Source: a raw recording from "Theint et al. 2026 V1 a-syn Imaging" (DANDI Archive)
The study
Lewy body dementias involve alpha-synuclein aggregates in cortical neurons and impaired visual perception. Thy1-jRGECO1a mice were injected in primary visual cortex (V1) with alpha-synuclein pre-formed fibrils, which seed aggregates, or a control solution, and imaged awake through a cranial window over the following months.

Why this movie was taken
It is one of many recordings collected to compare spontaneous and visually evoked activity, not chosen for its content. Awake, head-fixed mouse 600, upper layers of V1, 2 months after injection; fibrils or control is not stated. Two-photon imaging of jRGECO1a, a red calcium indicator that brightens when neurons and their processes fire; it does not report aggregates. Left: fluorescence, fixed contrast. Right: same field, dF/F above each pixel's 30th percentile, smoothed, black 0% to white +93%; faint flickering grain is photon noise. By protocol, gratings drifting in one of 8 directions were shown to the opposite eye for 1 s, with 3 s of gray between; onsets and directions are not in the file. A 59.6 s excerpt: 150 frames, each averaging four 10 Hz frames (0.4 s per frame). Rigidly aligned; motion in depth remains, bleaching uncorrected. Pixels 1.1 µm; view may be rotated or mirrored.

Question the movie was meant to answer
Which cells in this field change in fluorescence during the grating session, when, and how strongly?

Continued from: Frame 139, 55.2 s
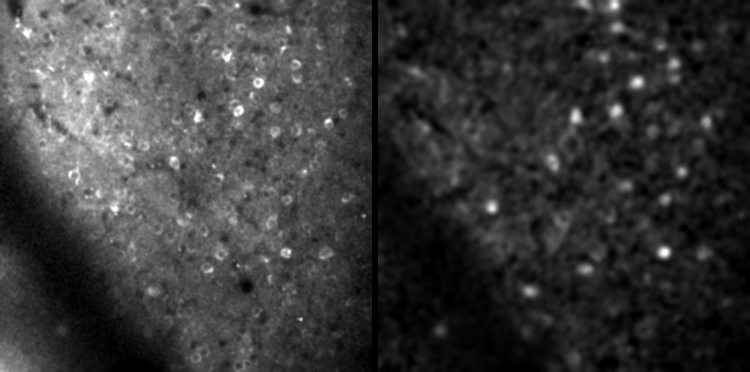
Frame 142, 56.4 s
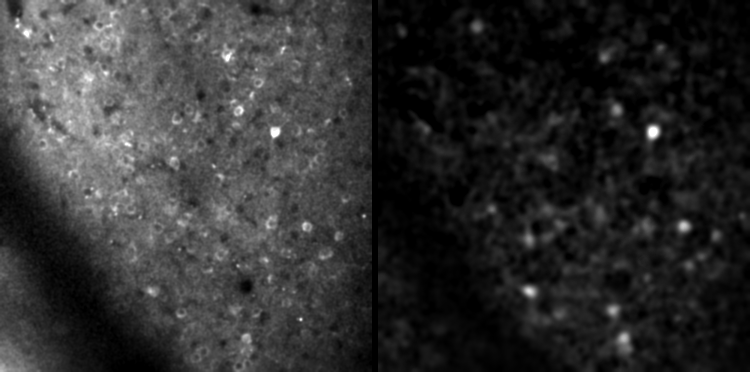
The long shared rise winds down, and one neuron fires its strongest burst as the surrounding neuropil falls. Neuropil peaks at 55.6 s, falls first at the end of the field above the large vessel by 56.0 s, and by 56.4 s is less than half its peak. It has thus outlasted a 1 s grating by more than a second, which favours arousal or movement.

The late-firing neuron was already a visible ring at 55.2 s. It is moderately active at 55.6 and 56.0 s, then fills in brightly at 56.4 s, so accumulating spikes explain it better than refocusing. Of the two neighbours that fired in turn, one fades by 55.6 s while the other remains strong through 56.0 s.

Near the vessel hole, the dominant upper cell disappears at 56.0 s as two new somata light up farther out, so a depth shift contributes. One of these dims sharply by 56.4 s with its ring still visible, suggesting that it also fired briefly.

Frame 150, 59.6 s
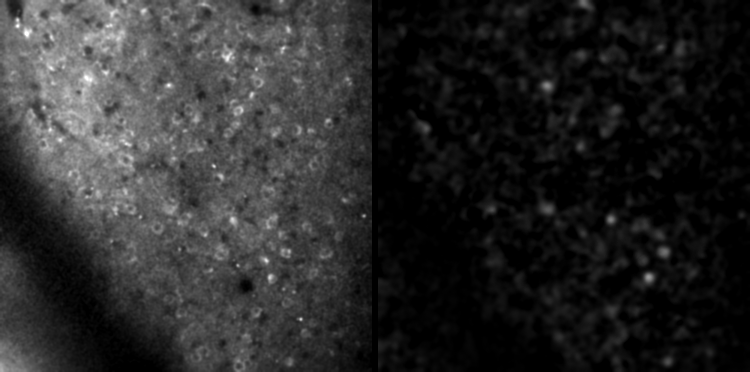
Firing winds down to near silence, then a weaker shared rise recruits a few neurons modestly. The late-firing neuron from 56.4 s halves by 56.8 s and is near baseline by 57.6 s with its ring still visible, as expected when a strong burst tails off. A vessel-side neuron flickers alongside it, brightening at 57.2 s and again at 58.0 s with a mid-field neighbour, probably through new spikes. At 57.6 s, signal remains mainly at the end above the large vessel, where new bright somata appear, so the tilt or depth shift probably recurs.

Neuropil is low at 56.8 to 57.6 s, so another 4 s slot goes unanswered in the pooled signal; the modest rise at 58.4 to 58.8 s comes late. By 59.2 s two cells beside and above the vessel hole are active; the lower persists at 59.6 s as another joins.

Overall, this excerpt shows brief, selective bursts in changing neurons. Beneath that turnover, some cells repeat at the grating interval. The clearest fired at eight successive slots from 1.2 to 29.2 s, then weakened.

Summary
Upper-layer V1 neurons, mainly pyramidal, combine visual, local and arousal-related inputs. When they spike, calcium entry brightens jRGECO1a. Firing was sparse and participation kept changing: a few somata burst for roughly 0.4–2 s, then others took over. Beneath this turnover, many cells kept the 4 s grating interval. One neuron fired at eight successive slots (1.2 to 29.2 s), then weakened; another beside the vessel hole rose at every slot from 1.2 to 49.2 s. A second set, including a far-side cell active at 35.2, 38.8 and 42.4 s, fired about 2 s later in the cycle.

Neuropil, which pools many dendrites and axons, followed the cycle poorly. It rose near 1.2, 5.2, 13.2, 17.2, 24.8 and 29.2 s, barely at 20.8 and 33.2 s, and as strongly or more at 22.8, 34.8–35.6, 42.4 and 55.2–56.0 s. Arousal or movement probably adds to it. Fast tilts (37.6, 46.0, 50.0, 56.0 s) and a slow focus drift over the minute mixed apparent with real activity.

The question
The movie answers this largely. Changes are scattered and brief, the strongest near the top of the +93% display. About a third of the 134 active sites measured (46) repeat at 4.0 s more than chance allows; almost none do at 3.6 or 4.4 s. Two other mice viewing gratings show the same excess at 4.0 s; three spontaneous sessions, two from this mouse, do not. Counted from the start of recording, the first set fires at nearly the same point of the cycle as most locked cells in those two mice, so it is probably visually driven. The later set is less certain, because tilt also repeats at 4 s. Onsets and directions are missing, so direction selectivity cannot be measured, nor fibril separated from control effects.

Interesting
1. Two sets of cells fire about 2 s apart within each cycle. The later set could be responses after the grating ends, recurrent activity, or stimulus-linked movement. Confidence is high for 4 s locking, low for the cause of the second phase. Stimulus timestamps, and gratings of varied duration, would decide.

2. Single cells carried the cycle better than the neuropil did. In other mice, neuropil answers gratings more reliably than somata (PMC5519560), so large off-cycle neuropil signals probably mask it here. Confidence is moderate. Recording pupil and running, with an activity-independent marker to correct depth, would separate visual, arousal and motion sources. The same data could show whether the long-running cell faded through adaptation, a change of state or focus drift.

3. Several tiny puncta stay bright from 0.0 to 59.6 s with little dF/F. They could be lipofuscin or jRGECO1a held in lysosomes, as reported in Thy1-jRGECO1a mice (PMC6181368); they are not evidence of alpha-synuclein. Persistence is fairly certain, identity is a guess. Spectral imaging, LAMP1 and phospho-synuclein staining could identify them.

